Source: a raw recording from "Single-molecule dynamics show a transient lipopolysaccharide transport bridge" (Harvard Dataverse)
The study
The authors label one subunit at a time (LptA, B, C, D or E) of the machine that carries LPS from the inner to the outer membrane, and film it in bacteria (inferred to be live Escherichia coli). Recordings at 0.1 s per frame are for tracking; slower ones are for spot lifetimes. Other sets vary LptC expression or inhibit LpxC.

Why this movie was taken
It is one of many recordings of LptA, the periplasmic subunit, in untreated cells, collected so that many single spots can be tracked. The file name suggests exponential growth; "LT23" is probably a strain code (unsure). Grey spots are fluorescently labelled LptA (tag and exact dye unknown). TIRF lights only the side of each cell next to the coverslip; cell outlines are not shown. No stimulus. 150 frames, 0.10 s apart, 0 to 15.2 s, the start of a 51 s recording. The view is a spot-rich 30.7 µm square, 0.080 µm per pixel, smoothed, static background subtracted, fixed contrast (brightest objects saturate), no bleach or drift correction. Spots are diffraction-limited; they can vanish by bleaching, blinking or leaving the lit zone, and some may be dye on the glass. Brightness and spot counts are not comparable between movies.

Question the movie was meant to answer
How do individual LptA spots behave over time in untreated cells: do they move or stay in place, and how far and for how long?

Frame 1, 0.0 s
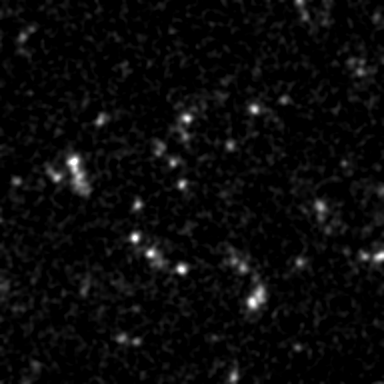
LptA is the periplasmic link in the machine that supplies *E. coli*'s outer membrane with LPS. From other work, LptB2FG uses ATP to lift LPS out of the inner membrane and pass it through LptC to LptA. LptA's β-jellyroll domains join end to end as a greasy slide to LptD/LptE, which inserts LPS into the outer surface. What is in question is how stable this bridge is, and motion can report on that. LptA tied to LptDE should barely move, LptA held only by the inner-membrane complex should drift slowly, and free LptA should cross much of a cell within one frame and blur into haze.

At the start, these unperturbed cells hold labelled LptA in at least two forms. Some is in compact, separate spots, sharp enough that the protein probably moved little during the exposure. Some is in dimmer, smeared signal, notably in an elongated patch about 3 µm long, roughly the length of one cell, with a bright focus at one end. That patch probably contains several LptA molecules, either mobile or too close to resolve. Isolated spots cannot be assigned to cells without outlines, and some may be dye on the glass. One frame cannot separate bridged from free LptA; persistence and displacement will have to do that.

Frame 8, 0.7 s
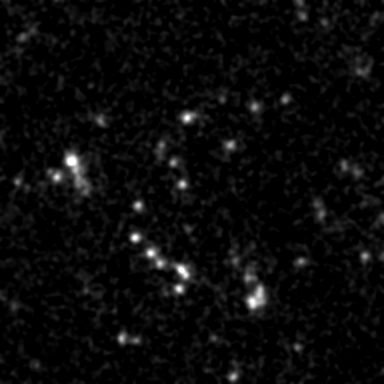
Much of the LptA seen as compact spots is held in place on the sub-second scale. Several well-separated spots in the middle of the field stay within about 0.1 µm over 0.7 s. In other work, single outer-membrane FepA stayed within about 0.18 µm and inner-membrane TonB within about 0.27 µm (PMC5147803), so such stillness leans toward LptA anchored through LptDE without proving it. It cannot tell whether LptC is also attached, so these need not be complete bridges, and label stuck to glass would look the same.

A second, mobile pool coexists with it. A dim, diffuse group rearranges from frame to frame, as expected of LptA moving during each exposure, although overlapping, blinking molecules could mimic this. The elongated patch keeps its fixed bright focus beside a fluctuating tail.

Late in the interval, a new spot emerges blurred and then sharpens about 1.6 µm from a stationary one, which itself becomes elongated. Mobile LptA may have slowed there, but two frames cannot establish capture; a fluorophore recovering from a dark state or entering the lit zone is also possible.

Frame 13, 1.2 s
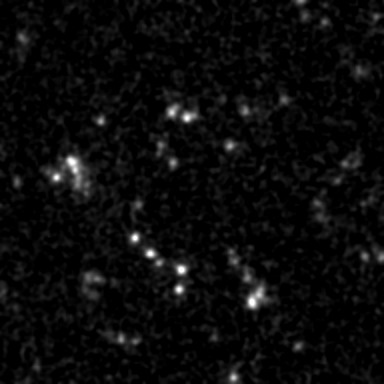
LptA stays split between a held pool and a mobile one, and a few spots now look as though they change state. Most of the anchored group in the middle of the field, including the late arrival noted earlier, keeps its positions for another 0.5 s. One member that had held since 0.0 s is lost within a single frame at 0.8 s, leaving no compact spot nearby, which fits bleaching at least as well as release. The late arrival's persistence supports real immobilisation, though it cannot identify the partner. Its elongated neighbour is compact again by 0.8 s, so an extra molecule there was only transient.

Beside another stationary spot, about 1.2 µm away, LptA signal is faint at 1.0 s, blurred at 1.1 s and compact at 1.2 s, as expected if a mobile molecule is slowing. Elsewhere one spot holds, weakens and blurs, then a compact spot appears about 0.9 µm away, suggesting release and movement of LptA, or replacement by another molecule. A spot that had already flickered at 0.2–0.3 s fades again over 1.1–1.2 s, so blinking is likely there. A broad patch roughly 2 µm across strengthens by 1.2 s, probably mobile LptA spreading its signal during the exposure within one cell.

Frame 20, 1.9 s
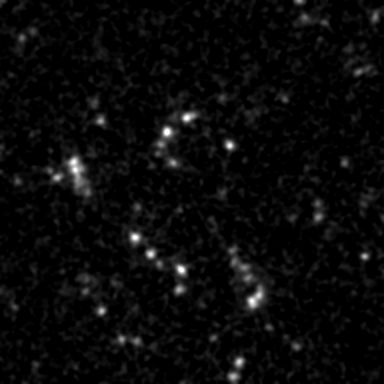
LptA keeps exchanging between mobile and held behaviour, with stops that differ greatly in length. The anchored group in the middle of the field still holds position, now for 1.9 s, as expected of LptA tied to the outer membrane (or dye on glass).

The spot I read as slowing at 1.2 s is gone by 1.3 s, so if it was slowing, it was only a brief pause. A faint streak then runs beside its stationary neighbour, and a compact spot appears at 1.9 s about 1.7 µm from the lost one. One mobile LptA probing a cell could do this, but so could two molecules.

Longer stops look possible too. The broad patch fades, and from 1.6 s a compact spot about 2.3 µm away sharpens and stays put, possibly LptA captured from the mobile pool. Another new spot near the field edge also persists from 1.6 s.

One mid-field spot dims at 1.7 s and returns in place at 1.8 s. That favours blinking over unbinding, so brief disappearances cannot be counted as bridge breakage.

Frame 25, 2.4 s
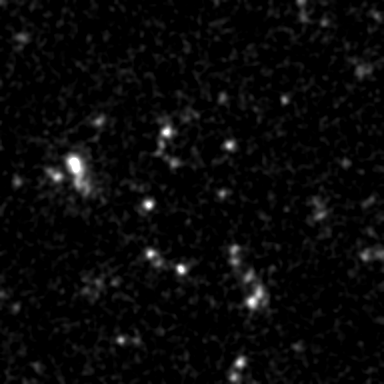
Several LptA stops end within a few tenths of a second, and one new stop begins. A spot in the middle of the field that had kept its place and brightness since 0.0 s is mostly lost at 2.3 s and gone at 2.4 s. Faint signal appears about 2.8 µm away at 2.3 s and is compact at 2.4 s. One freed LptA could have crossed that gap, but there is a nearer source: the new stop lies only about 0.9 µm from the flickering spot last seen at 1.9 s. A mobile LptA already in that cell therefore explains the stop at least as well, and the quick loss without haze at the old position suggests a bleached label.

Other stops end without a visible destination. A spot about 1.6 µm from a steady neighbour, the late arrival from 0.7 s, is gone by 2.3 s after about 1.6 s. Another blurs away over 2.1–2.2 s, and the one that settled from 1.6 s is gone by 2.4 s, so that stop lasted less than a second; unbinding and bleaching both fit. Several neighbours stay fixed, so the losses are individual rather than a focus change. The elongated patch's focus brightens from 2.2 s, perhaps because more LptA stops there, or dark labels recover.

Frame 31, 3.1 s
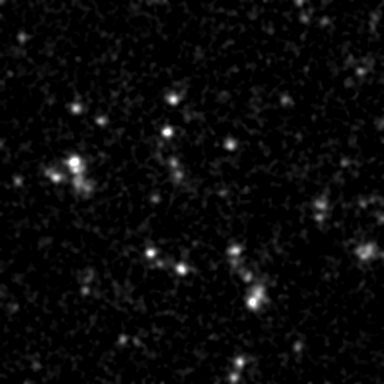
One LptA now shifts slowly without entering the fast pool. The bright mid-field spot that stopped at 2.4 s shifts, blurs and dims by 2.7 s, lies about 0.4 µm from its start at 2.8 s, vanishes at 2.9 s, then returns faintly, about 0.7 µm away in all. That is too slow for free LptA, but suits LptA held only by the inner-membrane complex, which could drift while it stays attached. A different molecule may account for the faint return.

Meanwhile LptA stops elsewhere. Near a steady spot, haze gives way to a blurred spot at 2.8 s, which is compact by 2.9 s, about 0.7 µm away, and stays put through 3.1 s, as expected of capture. Haze still moving nearby suggests other mobile copies. Another stop lasts only about 0.2 s, so not every contact holds. Several mid-field spots remain fixed, now for about 3 s, so bound lifetimes still look widely spread.

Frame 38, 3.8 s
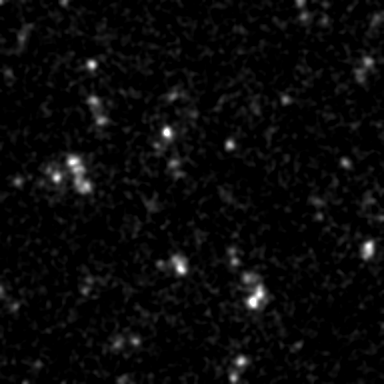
LptA that had been held since 0.0 s is lost in a cell that also contains moving LptA. A compact spot about 2.7 µm from a steady neighbour dims at 3.2 s, blurs at 3.3 s and is gone at 3.4 s. Haze lies in the cell at 3.5 s, and signal then gathers right beside the steady neighbour, elongating it by 3.8 s. Dimming with blur suits a loosening hold and escape. Yet haze was already present in this cell earlier, and it grows little after the loss, while total LptA signal in the cell drops by about two-thirds of what the spot carried. Bleaching, or leaving the lit zone, beside a second, mobile copy therefore fits at least as well.

Elsewhere LptA stops only briefly: the faint returned spot brightens at 3.2 s, shifts by about 0.2 µm and is gone by 3.4 s. That suits a short, loose contact, perhaps with the inner-membrane complex. Another spot weakens and smears over 3.6–3.8 s, again resembling loosening. New spots sharpen at 3.7–3.8 s, including one at the far end of the elongated patch, too recent to call captured. Several mid-field spots have still not moved, so these losses remain individual.

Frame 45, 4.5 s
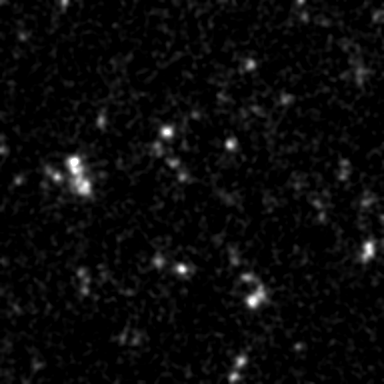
In the cell where a held LptA was lost by 3.4 s, the moving copy does not settle. The signal beside the steady spot loosens at 3.9 s and is gone by 4.0 s, when haze lies up to 3 µm away. At 4.4 s LptA brightens about 1.8 µm from the steady spot, then blurs again by 4.5 s. A faint LptA spot has stood at that place since 0.0 s, so the brightening is best read as a mobile copy pausing beside a fixed one, or as flicker of the fixed label, rather than an empty dock being filled.

Elsewhere haze condenses into a spot for about 0.3 s, shifts 0.4 µm and vanishes, probably another brief contact. LptA in a mid-field pair, jittery at first, holds from 4.1 s.

One bright spot dims at 3.9 s and is lost by 4.0 s with no clear haze, which fits bleaching or rapid escape. A long-held neighbour twice dims and recovers in place, so dimming alone is not release.

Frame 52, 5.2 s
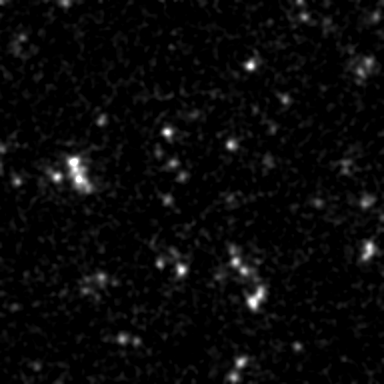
LptA in the elongated patch appears to lose one stop and gain another. The focus at its far end spreads into haze at 4.6 s, and from 4.9 s a new focus holds about 0.9 µm away, still present at 5.2 s. One LptA could have been released and re-docked, but several copies share this patch, so exchange is as likely.

In the cell with one steady, one faint fixed and one mobile LptA, the mobile copy keeps roaming. Extra signal blurs around the faint fixed spot over 4.6–4.8 s, then a compact spot about 3 µm from the steady neighbour peaks at 5.1 s, near the far end of the cell. By 5.2 s only the steady and faint fixed spots stand out. The two weak signals at 5.0 s are then one fixed and one moving LptA.

A faint mid-field LptA appears at 4.9 s and shifts about half a micrometre by 5.2 s, slow enough for attachment to the inner-membrane complex alone. The mid-field pair still holds, while another fixed spot dims at 4.7 and 5.0 s and recovers in place, again probably blinking.

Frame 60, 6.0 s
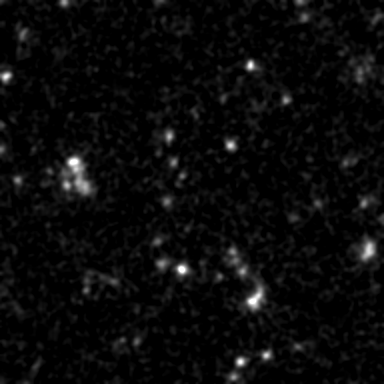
One LptA that had been firmly held lets go and stops again nearby. Beside the elongated patch, a spot that kept its place from 0.0 to 5.7 s shifts and blurs over 5.8–5.9 s, and at 6.0 s a compact spot stands about 1.0 µm away. The gradual blur favours release and re-stopping of one LptA, although a second copy cannot be excluded.

In the cell with a mobile copy, signal at the faint fixed spot stretches into a streak at 5.7 s, and at 5.9 s a compact spot stands about 2.7 µm from the steady neighbour. It lies about 0.4 µm from the 5.1 s stop, too far to call one docking site; confinement near the cell end would do the same. Another LptA vanishes by 5.3 s and returns within about 0.15 µm at 6.0 s, through blinking or rebinding.

One held LptA spot, in place since 1.9 s, loses about half its brightness over 5.4–5.6 s without moving, as if one of two labels were lost. It then lies 0.3–0.4 µm away at 6.0 s, perhaps loosening, but one frame cannot show that.

In the patch, the focus gained at 4.9 s is lost by 5.5 s as signal strengthens at the far end. Elsewhere one of two close spots dissolves into haze by 5.9 s, favouring release over bleaching.

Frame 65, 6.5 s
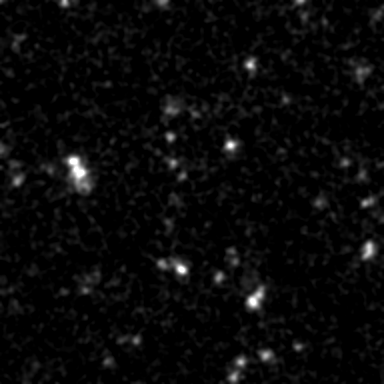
LptA's short and longer stops continue side by side. The LptA that re-stopped beside the elongated patch at 6.0 s stays close by until 6.3 s and is lost at 6.4 s, so its second stop lasted only about 0.3 s after a first of more than 5 s. Over 6.4–6.5 s a new focus builds inside the patch, about 0.9 µm from the bright end. One LptA may have relocated, but the patch holds several copies, so exchange fits as well.

In the cell with a mobile copy, haze spans about 1.5 µm at 6.1 s. The faint fixed spot brightens by about half at 6.2 s, fades back by 6.4 s with haze now beside the steady spot, and stays in place at 6.5 s. A mobile LptA passing over a fixed one explains this without a docking site.

In the lower field, a spot that reached full brightness in a single frame at 6.0 s holds position, as expected of a dark label switching on in held LptA, or of fast capture. Elsewhere an isolated LptA holds for about 0.3 s, then vanishes, suggesting a weak contact. A bright spot disappears within one frame without visible haze, more like bleaching. A long-held mid-field spot dims and recovers in place, so its anchor probably survived.

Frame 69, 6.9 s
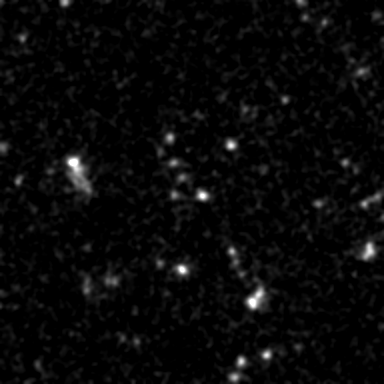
LptA takes up two new fixed positions that arise differently. In the middle of the field, haze present at 6.5 s gives way to a faint spot from 6.7 s that holds through 6.9 s, as expected if mobile LptA is captured there. About 2.3 µm from it, a bright spot goes from barely visible at 6.6 s to full brightness at 6.7 s, then stays put. That abrupt onset suits a dark label switching on in LptA already held, although fast docking during the exposure would look similar.

Other contacts are brief. In the elongated patch, the focus built by 6.5 s has dissolved into the tail by 6.6 s while its bright end stays fixed, so release fits better than bleaching. Another haze sharpens only at 6.6 s and has spread again by 6.8 s, probably a failed stop.

In the cell with a mobile copy, the steady spot and the faint fixed one about 1.8 µm from it are the only clear signals from 6.6 s; the mobile LptA has not stopped anywhere visible. One bright upper-field spot, held for about 2 s, vanishes in a single frame without nearby haze, more like bleaching.

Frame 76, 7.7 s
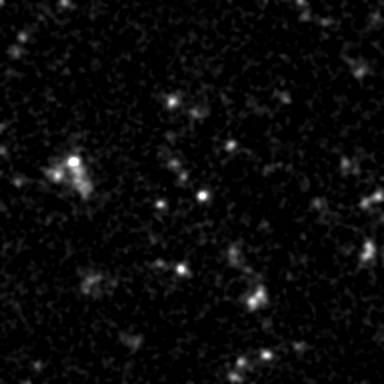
Mobile LptA appears to be captured while older stops end, and two places are occupied again. In the upper middle of the field, haze at 7.0 s condenses into a spot at 7.1 s that creeps about 0.3 µm before brightening and settling by 7.5–7.7 s. It settles within about 0.2 µm of where LptA stood from 2.9 to 3.7 s, so this could be one docking site used twice. A steady spot about 2.8 µm away fades by 7.4 s, but the two coexist at 7.1 s, so this is not simply one LptA hopping between sites.

Beside the elongated patch, a spot returns by 7.5 s within about 0.1 µm of the place LptA held until 5.7 s. With its excursion to a second stop at 6.0–6.3 s in between, a reused site is likely, though a new copy or a recovered label would look the same.

A relocation is plausible nearby: a faint spot, probably the one I read as captured at 6.7 s, weakens by 7.3 s. Haze gathers about 1.4 µm away at 7.4 s and is compact at 7.5–7.7 s. If one molecule moved, its first stop lasted well under a second; bleaching plus another copy also fits. Elsewhere, haze keeps reshaping without settling, while several bright spots hold position.

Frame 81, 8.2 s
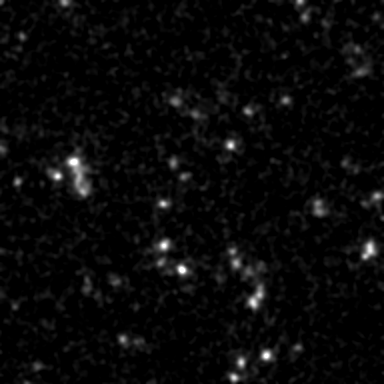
LptA keeps switching between mobile and held states, with one particularly clear arrival. In the middle of the field, haze about 1 µm across at 8.1 s becomes a compact spot at 8.2 s, about 2.4 µm from a long-held one. A mobile copy has probably stopped there, though one frame cannot show capture. In the lower field, haze around a dim, fixed spot gives way to a second spot about 1.2 µm from it, which holds from 8.0 s. LptA stood at this same place earlier, from 0.0 to 3.4 s and again at 5.1–5.8 s, so a site is reoccupied or a label there has recovered.

A bright mid-field LptA, probably the one that switched on at 6.7 s, dims without moving at 8.0 s and is gone at 8.1 s, leaving no haze. That favours bleaching. The arrival lies about 5 µm away, too far to be a likely hop.

LptA in the upper middle, probably captured at 7.1 s, creeps about 0.25 µm and dims at 8.2 s, perhaps on a loosening anchor. Another spot dims twice and recovers nearly in place, suggesting blinking.

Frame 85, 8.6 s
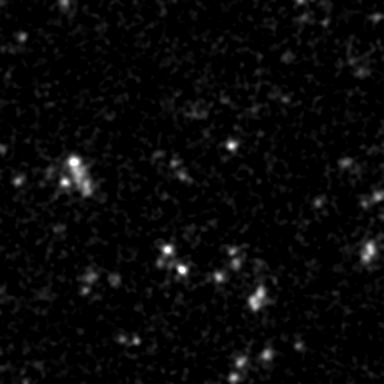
The clearest LptA arrival at 8.2 s does not last in place. That spot, about 2.4 µm from the long-held one, dims at 8.3 s and is gone by 8.4 s, then signal returns about 0.4 µm away at 8.5 s and is bright at 8.6 s. A brief release and re-docking nearby fits, though so does a second copy, so I would not call the 8.2 s arrival a stable capture. Another LptA about 3.3 µm from it shifts, broadens and sharpens by 8.4 s, then vanishes at 8.6 s. The two coexist at 8.3 and 8.5 s, so one hopping molecule cannot explain both.

Beside the elongated patch, the returned spot is lost by 8.4 s and LptA stands at 8.6 s about 0.8 µm away, within about 0.2 µm of its stop at 6.0–6.3 s. The two positions have been taken in turn and never together, as expected of one LptA moving between two docking sites, although separate blinking copies remain possible.

In the upper middle, one LptA disappears by 8.3 s; its neighbour smears first, suggesting loosening. In the lower field, the LptA that reappeared at 8.0 s still holds beside its dim, fixed neighbour.

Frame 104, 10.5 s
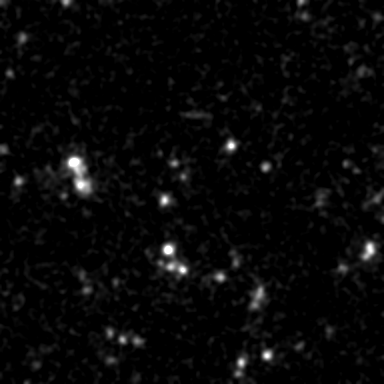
LptA now shows one firm hold beside looser and shorter ones. In the middle of the field, the spot that turned bright at 8.6 s stays within about 0.1 µm through 10.5 s, as expected of LptA anchored through LptDE. About 4 µm away another copy is not quite rigid: a faint blur at 8.9 s is gone at 9.2 s, and a spot forms there at 9.6 s, brightens and persists to 10.5 s, but wanders up to about 0.4 µm. That suits LptA carried by the inner-membrane complex better than a complete bridge, though I cannot see its partner.

A briefer contact leaves a clearer trace: in the lower left, haze becomes a compact spot from 9.3 s that holds for about half a second, fades at 9.8 s and is spread over about 3 µm by 10.2 s, as expected of release rather than bleaching.

Beside the elongated patch, LptA leaves its second position after 8.8 s and is back at the first over 9.1–9.6 s, dimmer than before. A separate dim spot appears about 1.4 µm from it at 9.2 s and outlasts it. Inside the patch, a focus about 2 µm from the bright end is too new to call captured.

The lower-field pair remains at 10.5 s. Another spot disappears and returns within about 0.15 µm, more like blinking.

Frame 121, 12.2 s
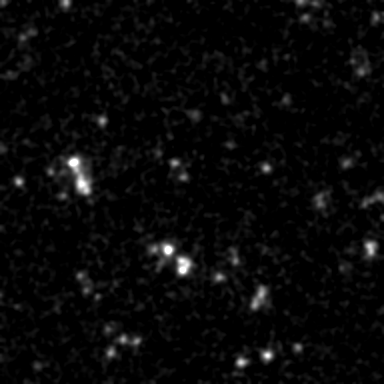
LptA stops of very different kinds ended or lengthened here. One mid-field LptA, possibly the wandering copy described at 10.5 s, shifts about 0.4 µm by 11.1 s, dims, is blurred at 11.4–11.6 s and is gone by 11.9 s. Loosening before loss suits a weak hold, perhaps by the inner-membrane complex, though bleaching could have ended it. Another bright mid-field LptA, about 6 µm away, behaves very differently: held since 0.0 s, it is still at full brightness at 12.0 s and is lost in a single frame at 12.1 s without moving or leaving haze. One-step loss fits bleaching or a dark state of a single label better than release.

In the elongated patch, the focus about 2 µm from the bright end remains through 12.2 s. That supports a longer stop, although its changing shape suggests several copies share the site. The lower-field pair and the firm mid-field spot from 8.6 s also hold.

New LptA gathers beside one anchored spot at 11.9 s and is a distinct lobe about 0.7 µm away at 12.2 s, too recent to call captured.

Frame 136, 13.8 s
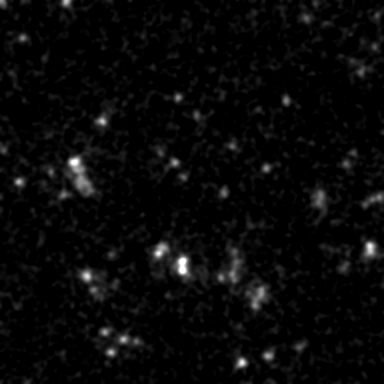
One of the firmest LptA signals ends beside a mobile companion, while a recent arrival proves firmer. The bright mid-field spot, in place since 8.6 s, holds through 13.7 s, about 5 s in all. Fainter LptA comes and goes beside it, compact about 0.9 µm away at 13.1 s and streaked at 13.5 s. At 13.6–13.7 s the companion is compact about 0.9 µm away while the held spot is still bright. By 13.8 s the held spot is gone, leaving two dimmer lobes 0.5–0.9 µm away. Because both were visible just before, bleaching of the held label beside a mobile companion is the simpler reading, though release cannot be excluded.

The LptA lobe I called too recent at 12.2 s still stands about 0.7 µm from its anchored neighbour at 13.8 s, which supports capture.

In the elongated patch, the focus about 2 µm from the bright end spreads at 12.4 s and stays diffuse to 13.8 s, so that longer stop probably ended by release, as bleaching alone would not add haze.

Elsewhere, one mid-field LptA appears by 13.3 s and holds position, whereas another lasts only a few tenths of a second.

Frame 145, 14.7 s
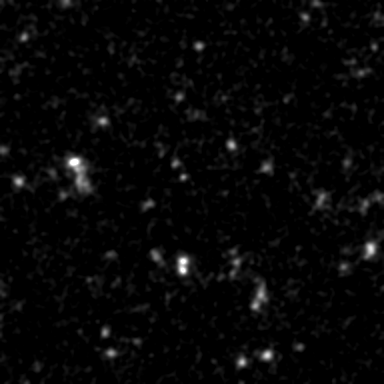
The mobile companion, rather than the firmly held LptA, makes the next stop. One bright compact spot stands at 13.9 s within about 0.2 µm of where the companion lay at 13.6–13.7 s, holds through 14.1 s, blurs at 14.2 s and is lost by 14.3 s. This continuity supports a bleached held label and one surviving mobile copy. Faint signal lies beside the anchored pair at 14.4 s, and a dim smear returns about 0.4 µm from the lost spot at 14.7 s, either the same LptA probing the area or another. The anchored pair, including the lobe gained at 12.2 s, still holds, strengthening the case for capture there.

In the lower left, one LptA loosens more gradually: its compact spot dims at 13.9 s, blurs at 14.1 s and is only haze by 14.3–14.4 s, as expected of release. One of the lower-field pair, in place since 8.0 s, drops out between 13.8 and 14.0 s without haze, more like bleaching.

The mid-field spot gained by 13.3 s weakens from 14.2 s and is barely visible at 14.7 s. LptA reappears, dimmer, from 14.6 s within about 0.1 µm of the place where the 12 s hold ended, through a recovered label or reoccupation.

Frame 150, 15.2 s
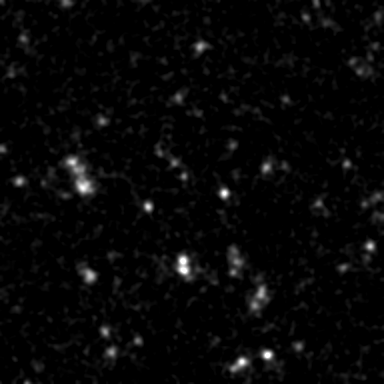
LptA makes or renews several stops as this stretch ends. In the middle of the field, a spot barely visible at 14.7 s is faint at 14.8 s, bright and compact by 14.9 s, and holds within about 0.1 µm to 15.2 s. LptA had stood at this place since 13.3 s at about half the brightness, so a second label joining or recovering fits better than a first docking. The dim spot that reappeared about 4 µm away fades meanwhile, but both coexist, so this is not simply one LptA hopping.

Another LptA settles gradually. A smear lost after 14.7 s is replaced from 15.0 s by a blurred spot that shifts about 0.4 µm and sharpens by 15.2 s, close to where the smear was. This suits slowing on a loose hold. Lower-left haze also condenses from 15.0 s.

In the elongated patch, LptA again concentrates about 2 µm from the bright end from 15.1 s, consistent with a reused site, while the bright end falls to about half at 15.2 s, perhaps as one copy leaves or blinks. The smear beside the anchored pair is gone by 15.0 s, but the pair holds. LptA thus ranges from sub-second stops to holds of seconds, though photophysics blurs the true lifetimes.

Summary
LptA is the periplasmic part of the bridge that carries LPS from LptB2FGC in the inner membrane to LptDE in the outer membrane. In these unperturbed cells it behaved as a mixed population throughout 15.2 s. Some LptA was held: several spots, including the lower member of the late anchored pair, keep the same places at 0.0, 3.1, 6.5, 8.6 and 15.2 s, apart from a creep of about 0.12 µm shared by the whole field. Other LptA was mobile haze that sharpened into spots and dissolved again.

Likely stops occurred at 1.9, 2.9, 7.1 and 8.6 s, and a companion gained beside an anchored spot at 12.2 s still stood at 15.2 s. The clearest releases leave blur or haze, at 5.8–5.9, 9.8–10.2 and 14.1–14.4 s. Several long holds instead end in one frame without haze (8.1, 12.1, 13.8 s), as expected of bleaching. Some LptA shifted about 0.4 µm before loss, as at 2.8 and 11.1 s, suggesting a looser hold. Individual contacts therefore probably form and break independently, though blinking, bleaching and second copies mimic many of these events.

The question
The movie answers this partly. LptA does both: held spots stay within about 0.1 µm of one another's frame, some sites for the full 15.2 s (compare 0.0, 8.6 and 15.2 s), others for about 4–5 s (1.9–5.9, 8.6–13.7 s), while brief stops last 0.2–0.5 s (6.2–6.4, 9.3–9.7 s). Among spots trackable for a second, only about 3–6% of displacements over 0.7 s exceed 0.25 µm. In one LptD recording from the same study, with few tracks, that share was 0–2%; in two LptC recordings it was about 13–37%. Trackable LptA thus behaves more like the outer-membrane subunit than like LptC. Loosely held LptA shifts 0.4–0.7 µm over several tenths of a second (2.4–3.1 s). Fast hops cannot be measured: the longest apparent one, 2.8 µm at 2.2–2.4 s, is better explained by a mobile copy already near the landing place.

Occupied sites are clearer than individual lifetimes, because one LptA may replace another, labels bleach, and dye on glass looks anchored. Without LptC or LptDE visible, the binding partners remain inferred.

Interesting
1. Beside the elongated patch, LptA alternates between two places 0.8–1.0 µm apart (first place 0.0–5.7, 7.5–8.3 and 9.1–9.6 s; second place 6.0–6.3 and 8.6–8.8 s) and never occupies both at once. One LptA may shuttle between two LptDE docking sites. Confidence is moderate for reused places and low for one molecule; co-imaging LptA with LptD or LptE should show whether both places contain LptDE.

2. Some LptA wanders before disappearing (2.4–3.1, 9.6–11.7 s). It may be held only by the inner-membrane complex, so a bridge could open at its outer end first. Both cases lie along one cell-length track, about 3.5 µm long, where never more than one compact spot is seen at a time. Confidence is low; compare step sizes with labelled LptC, and disrupt the LptA–LptD contact, which should enlarge this class.

3. One mid-field site holds LptA from 0.0 to 12.0 s, loses it in one frame, and carries dimmer signal again at 14.6–14.9 s within about 0.1 µm. Either a label recovered or a second LptA took the same place, which would mean the docking site outlives its occupant. Confidence is low; two-colour LptA labelling would separate a returning label from a replacement, and fixed cells would show how often blinking alone does this.

